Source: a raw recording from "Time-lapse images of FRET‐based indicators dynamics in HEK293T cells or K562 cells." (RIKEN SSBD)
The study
Clustered protocadherins are cell-surface adhesion proteins involved in neuronal self-recognition. Two separately transfected populations of live human HEK293T cells were mixed and imaged 24 h later by confocal microscopy (Olympus FV1000, 60x). One expresses mouse protocadherin γB2 with the donor mTurquoise2 in extracellular domain EC1; the other expresses γB2 with the acceptor Venus in EC5. Both lack the intracellular domain and here carry the original (pre-optimization) linkers.

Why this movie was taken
It is one of a set of close-ups of single donor-acceptor cell contacts, made to compare original with optimized linkers and matched with mismatched protocadherin pairs. Both panels show the same 27.6 x 7.2 µm field: top, cyan, donor (405 nm excitation); bottom, yellow, Venus excited directly at 515 nm (not a FRET channel). Single plane, 60 frames about 1.06 s apart, 0 to 62.7 s. Between frames 10 (9.6 s) and 11 (10.7 s), a brief full-power 515 nm pulse was aimed at an undrawn 2.8 µm circle, about 31% from the left and 65% from the top of each panel. Donor brightening there would indicate FRET. Lightly smoothed, enlarged 3x, fixed contrast per channel, no drift or fading correction; the brightest donor pixels saturate. Temperature unknown.

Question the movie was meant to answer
Does the donor signal at the targeted spot change after the pulse, and how does each channel behave there and along the rest of the contact over the minute?

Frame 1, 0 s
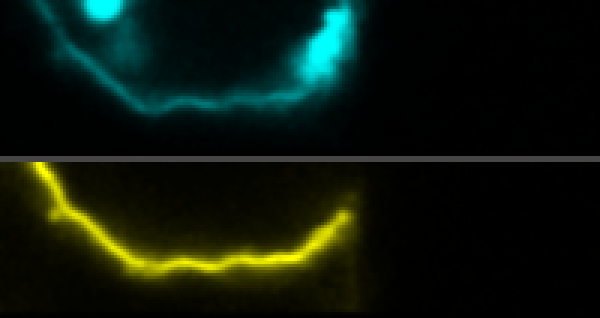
Two HEK293T cells meet along a contact where protocadherin γB2 from one probably binds γB2 from the other. In structural studies, clustered protocadherins pair homophilically across the gap, with EC1 to EC4 of opposing molecules lying antiparallel. That arrangement should bring mTurquoise2 on EC1 close to Venus on the partner's EC5, so excited donor can pass energy to the acceptor and appear dimmer. Because both proteins lack the intracellular domain, the contact tests extracellular binding without the normal cytoplasmic tail. The coming pulse should destroy Venus in one small patch; if FRET is occurring there, the donor should brighten as it loses its acceptor.

The contact is intact and not yet bleached. Venus-γB2 forms a continuous, concentrated line, and mTurquoise2-γB2 follows the same bends more faintly, as expected if γB2 from both cells has accumulated at the junction. This overlap fits trans pairing but cannot prove it, since the light microscope cannot resolve the nanometre distances FRET requires. The donor cell probably lies inside the curve, where two saturated mTurquoise2 masses sit; these may be intracellular stores or aggregates, and the one near the far end abuts the contact. The target, just past the lower bend, carries both labels, with the donor dim and unsaturated, so brightening could be detected.

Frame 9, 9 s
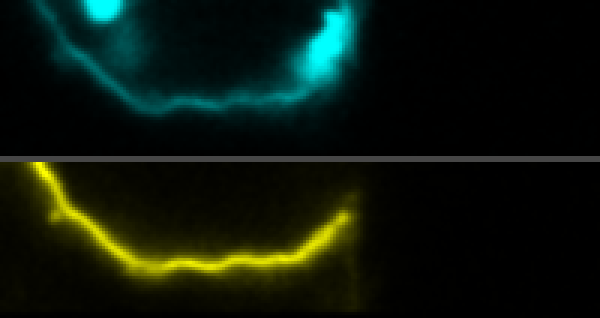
The γB2-rich contact holds steady through the pre-pulse baseline: its bends stay in place, and neither label visibly redistributes along it. A junction that keeps its shape for 9 s suggests the adhesion is stable on this timescale, although individual molecules could still exchange within it unseen. The mTurquoise2 masses in the donor cell also stay put, as stores or aggregates would.

Venus-γB2 dims slightly and gradually along the whole contact, with no local gap. Protein leaving the junction could cause this, but the uniform loss without a change in shape better fits mild photobleaching from repeated 515 nm imaging. Meanwhile, mTurquoise2 on the contact shows no clear trend beyond flicker, including at the target. Such a small acceptor loss would unmask little donor even if FRET were occurring, so this does not argue against FRET. It does mean that Venus loss from the pulse must be judged against this background fading.

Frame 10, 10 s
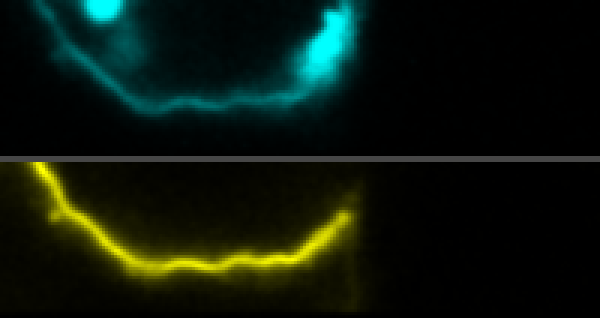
The γB2 contact is essentially unchanged in this last frame before the pulse, so it sets the reference for what follows. Venus-γB2 still runs unbroken through the target, within about 2% of its average baseline level there and in the contact on either side, so no local patch of acceptor has been destroyed. mTurquoise2-γB2 at the same spot stays within its earlier flicker of roughly 1.5%, as expected when its possible FRET partners are intact. The junction's small undulations shift only slightly, no more than ordinary membrane jitter, and the donor cell's bright masses stay in place.

With both labels this steady, any sudden, local change larger than a few percent at the target in the next second can be assigned to the pulse rather than to movement or fading. Nothing here yet argues for or against FRET, because the acceptor has not been removed.

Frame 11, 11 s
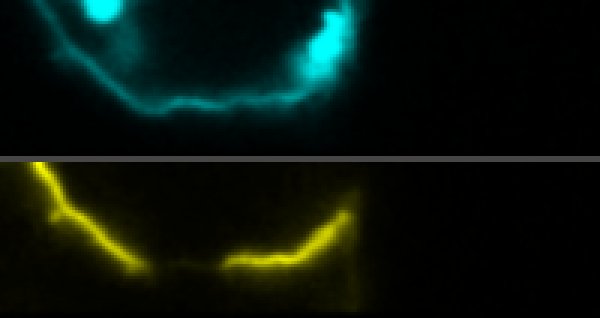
The pulse has now destroyed about 90% of the Venus fluorescence in one patch of the contact, and the donor there has brightened at once. Venus-γB2 drops to a faint thread across about 3 µm at the target, while the contact on either side stays bright but also dims, by about 15% at 3 µm from the centre and less farther away, probably from the outer part of the pulse. The γB2 proteins themselves are probably still there, carrying dark fluorophores: mTurquoise2-γB2 runs unbroken through the same stretch, so the junction has not torn or retracted.

At the target, mTurquoise2-γB2 rises by about 17% in this single frame, some ten times its baseline flicker, while the flanks stay within about 1% of baseline. The extra donor light is therefore where the acceptor was lost, as expected if donors paired across the contact have been dequenched; it corresponds to an apparent FRET efficiency near 15%. Light effects on the fluorophores remain an alternative: in other work, CFP and Cerulean brightened 10 to 15% after yellow-excitation light without any YFP, and bleached YFP can become cyan-emitting (PMC3072413).

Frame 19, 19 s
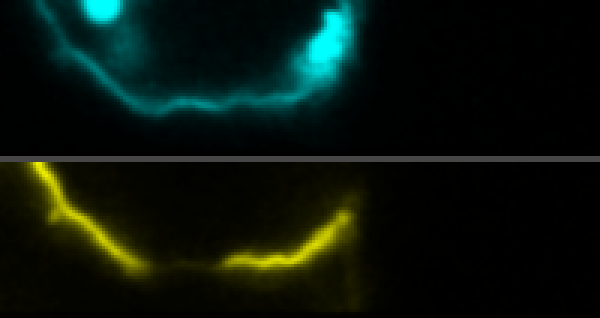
The γB2 junction keeps its bleached patch almost unchanged for about 8 s, so its proteins exchange little along the contact. The Venus-γB2 gap keeps its width and edge profile; only the thread across it brightens slightly, from about 10% to 13% of the pre-pulse level. That evenly spread gain, without inward movement from the flanks, could be a few mobile molecules or Venus returning from a reversible dark state. A freely diffusing membrane protein, at a typical 0.1 µm²/s or more, should have noticeably blurred the edges by now. γB2 is therefore probably held by its partners across the gap and by crowding among its neighbours, without help from its missing intracellular domain.

The flanking Venus-γB2 fades only slightly, more like continued imaging bleaching than protein draining into the gap.

mTurquoise2-γB2 at the target stays 15 to 20% above its pre-pulse level, while the flanks change by no more than about 4%. A step that holds while the acceptor stays missing is what lasting dequenching predicts, and it is far outside the flicker.

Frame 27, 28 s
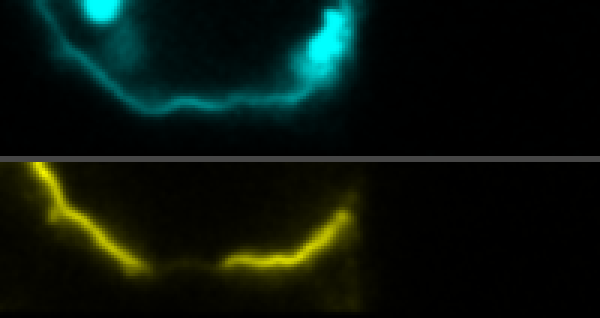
The γB2 junction still has not refilled its bleached patch about 17 s after the pulse, which strengthens the case for slow exchange. The Venus-γB2 gap keeps its width and fairly abrupt edges, and the thread across it stays faint, having levelled off at about 14% of its original brightness. At 0.1 µm²/s, free diffusion would by now have spread label over some 2 µm, enough to fill much of the gap, so most γB2 here probably moves at least tenfold more slowly. Binding across the contact and packing within it could both contribute. The flanks continue their slight fading, as expected from imaging.

mTurquoise2-γB2 holds at about 20% above its pre-pulse level at the target, while the flanks remain near baseline. It is brighter there than in the stretch toward the far donor mass. Part of that contrast reflects uneven γB2 density or membrane tilt, since the target was already roughly 14% brighter before the pulse, but the step has grown to about 23%. The added part appeared with the loss of acceptor, as local dequenching predicts.

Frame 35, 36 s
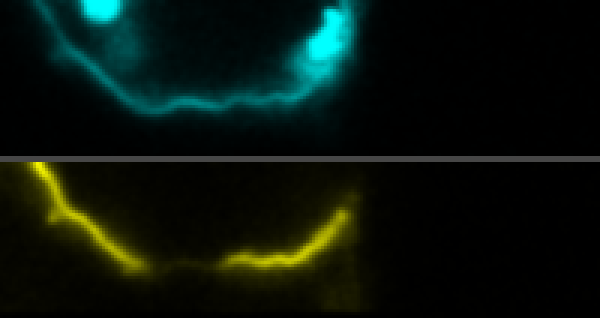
The γB2 junction still has not refilled its bleached patch about 26 s after the pulse, so little Venus-γB2 enters from the flanks even over this longer wait. The gap keeps its width and only a faint thread crosses it, while the flanks fade slightly, probably from imaging. Even allowing for that fading, the patch has gained almost nothing in the last 10 s.

mTurquoise2-γB2 neither climbs nor relaxes at the target, staying about 18% above its pre-pulse level. Because this is a change in time at the same spot, a fixed difference in γB2 density cannot produce it; a lasting loss of acceptors would.

The far donor mass has begun to shrink: its saturated core, steady until about 25 s, is now clearly smaller, and its edge facing the contact starts to recede. The mass near the other end does not shrink, so donor bleaching is an unlikely cause; stored γB2 may be moving, or the mass may be leaving the focal plane.

Between the gap and that mass, the contact ripples by a few tens of nanometres, and both labels move together. The membranes are probably held together by γB2, although sample or scan jitter could contribute.

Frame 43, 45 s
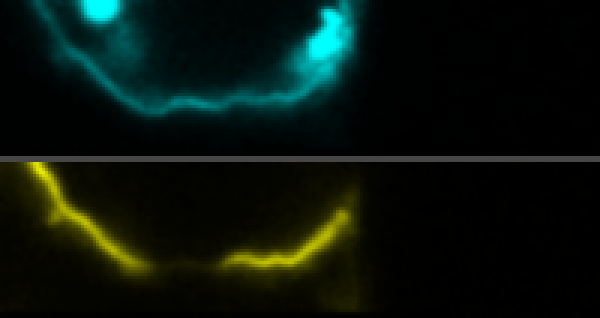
The γB2 junction stays locked in place about 35 s after the pulse, and the bleached patch still shows no further recovery. The flanking Venus-γB2 has not moved inward, and the faint thread across the gap is slightly dimmer than at 28 s, as expected if the few bright Venus molecules there are bleached by imaging faster than new ones arrive. Even at 0.01 µm²/s, diffusion would by now have softened each edge over nearly 1 µm; the edges have barely widened, so most γB2 here moves several times more slowly still, held by binding or packing.

mTurquoise2-γB2 at the target remains level, still about 18% above its pre-pulse brightness, so the dequenched state has not relaxed while the acceptor is missing.

The far donor mass goes on shrinking and draws back slightly, so the donor cell's membrane beneath it becomes easier to follow.

On the unbleached flank nearer the first donor mass, a short spur leaves the contact on the side away from the donor cell. Venus-γB2 marks it clearly and mTurquoise2-γB2 faintly, so it may be a fold or small protrusion where both membranes stay paired. It also keeps its shape.

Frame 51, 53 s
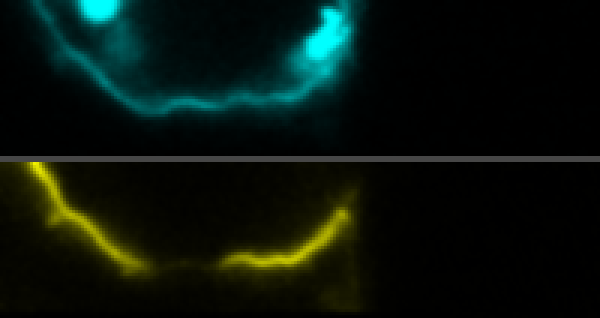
The γB2 junction barely changes over these 8 s, and about 43 s after the pulse the Venus-γB2 gap is still unfilled. Its width holds, only a trace of signal crosses it, and neither flank advances inward. Bound or crowded acceptor molecules would behave this way. The gap directly measures only Venus-γB2 in the acceptor cell: mTurquoise2-γB2 was not bleached, so slow exchange on the donor side is inferred from probable pairing rather than seen.

mTurquoise2-γB2 stays continuous through the target at about 18% above its pre-pulse level, with no change beyond flicker. Because the acceptor has not returned, a lasting dequenched donor should indeed stay level. A light-induced change in the fluorophores could also last this long, so the plateau supports FRET without excluding such a contribution.

The spur on the near flank and the far bends persist with slight shifts, so the two membranes remain attached. The flanks are a few percent dimmer in Venus, consistent with continued imaging bleaching.

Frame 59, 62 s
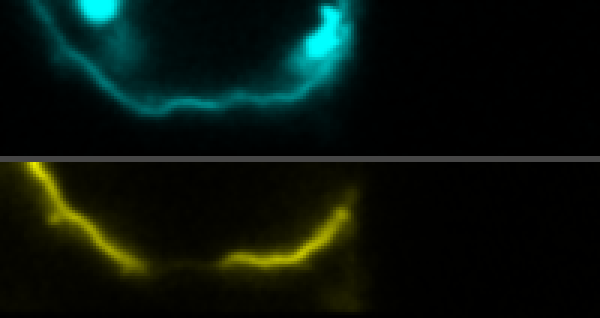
The γB2 junction ends the minute intact, with a bleached patch that has hardly refilled. About 52 s after the pulse, Venus-γB2 still stops on both sides of the gap, whose width and edges have barely changed, and only a trace crosses it. Spreading this slow implies a diffusion coefficient of no more than about 0.002 µm²/s for most acceptor-side γB2, which therefore stays put for at least a minute, probably through binding across the contact and packing, even without its intracellular domain. The flanks have lost about a fifth of the Venus they had just after the pulse, gradually, as imaging bleaching would cause.

mTurquoise2-γB2 at the target remains about 19% above its pre-pulse level; its rise at the pulse has neither grown clearly nor reversed. On the flanks it is within a few percent of baseline. Lasting dequenching would look like this, and the modest size may mean that the original linkers hold the fluorophores unfavourably. FRET across the contact is the best explanation; a donor contact without acceptor, given the same pulse, would be needed to exclude direct light effects on the fluorophores.

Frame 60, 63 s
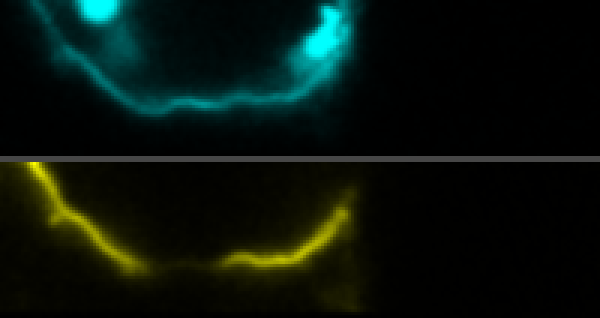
The γB2 junction does not visibly change over this last second, as expected for a contact whose acceptor-side molecules have barely exchanged in the 52 s since the pulse. Venus-γB2 still stops at the same two edges, with only a trace across the gap, and the spur on the near flank remains.

mTurquoise2-γB2 runs unbroken through the target, still about 20% above its pre-pulse level. Frame-to-frame variation there is only 1 to 2%, so membrane jitter and noise cannot account for the rise.

The movie therefore ends with slow Venus-γB2 exchange well supported and a local, lasting donor gain that favours FRET. Trans binding remains the probable anchor, but this contact alone cannot separate it from crowding; a mismatched pair or Venus-γB2 on free membrane would help, and donor exposed to the pulse without acceptor would test for direct light effects.

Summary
Two HEK293T cells hold a contact where γB2 from each side accumulates. Homophilic pairing across the gap, known from structural work including γB2 itself (PMC5106212), probably concentrates both proteins there. It should bring mTurquoise2 close enough to Venus for FRET, so destroying Venus should brighten the donor. From 0 to 9.6 s the junction kept its shape while Venus-γB2 faded by a few percent, probably from imaging. By 10.7 s the pulse had removed about 90% of the Venus signal from about 3 µm of contact and dimmed the nearby flanks by 10 to 20%. mTurquoise2-γB2 ran unbroken through the patch, so the junction was not torn, and it brightened there by about 17% in that one frame. Both changes lasted to 62.7 s. The Venus gap kept its width and nearly its edge profile, so acceptor-side γB2 exchanged little for 52 s even without its intracellular domain. Trans binding and crowding are the likely causes. The flanks faded gradually. From about 25 s, the donor mass near the far end shrank and drew back slightly from the contact.

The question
Yes, the donor changes. mTurquoise2-γB2 at the target steps up by about 17% between 9.6 and 10.7 s, against a baseline flicker of 1.6%, and averages 18% above baseline to the end with no trend. The flanks stay within about 1% at the pulse and within a few percent afterwards, and along the contact the rise follows the loss of Venus. Venus falls to about 10% at the target, regains only 3 to 4 percentage points over about 15 s, and then stays flat or fades; its flanks lose about a fifth of their post-pulse signal by the end. This fits FRET with an apparent efficiency near 15%. Cyan proteins can brighten 10 to 15% after yellow-excitation light alone, and bleached YFP can turn cyan-emitting (PMC3072413), so a light effect could contribute. Linkers argue for real FRET: three other original-linker contacts rose by 15 to 17%, and two optimized-linker contacts by about 39 and 50%. A donor-only contact and mismatched pairs would settle it.

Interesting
1. Acceptor-side γB2 barely exchanges without its intracellular domain, with apparent diffusion no faster than about 0.002 µm²/s. Extracellular binding or lattice-like packing may be enough to hold it; the related γB4 without its intracellular domain forms an ordered zigzag array between HEK293 cells (PMC11830823). Slow exchange is well supported; the mechanism is not. Compare recovery with Venus-γB2 on free membrane, a mismatched pair and trans-binding mutants, and bleach the donor side too.

2. The far donor mass is steady until about 25 s, then its saturated core shrinks by about a quarter and moves about 0.2 µm. It could be a γB2-rich compartment or membrane fold moving, or trafficking of stored protein. The near mass does not shrink, so bleaching is unlikely, but in a single plane it could be a shift out of focus. Z-stacks with endosome, Golgi and plasma-membrane markers would separate these.

3. Venus-γB2 is about nine times brighter along the contact than along what appears to be the acceptor cell's free edge at the far end. Trans binding may trap γB2 at the contact. I am sure of the contrast, less of the cause, since folded or tilted membranes also look brighter. Compare with a non-adhesive membrane marker and mismatched pairs.

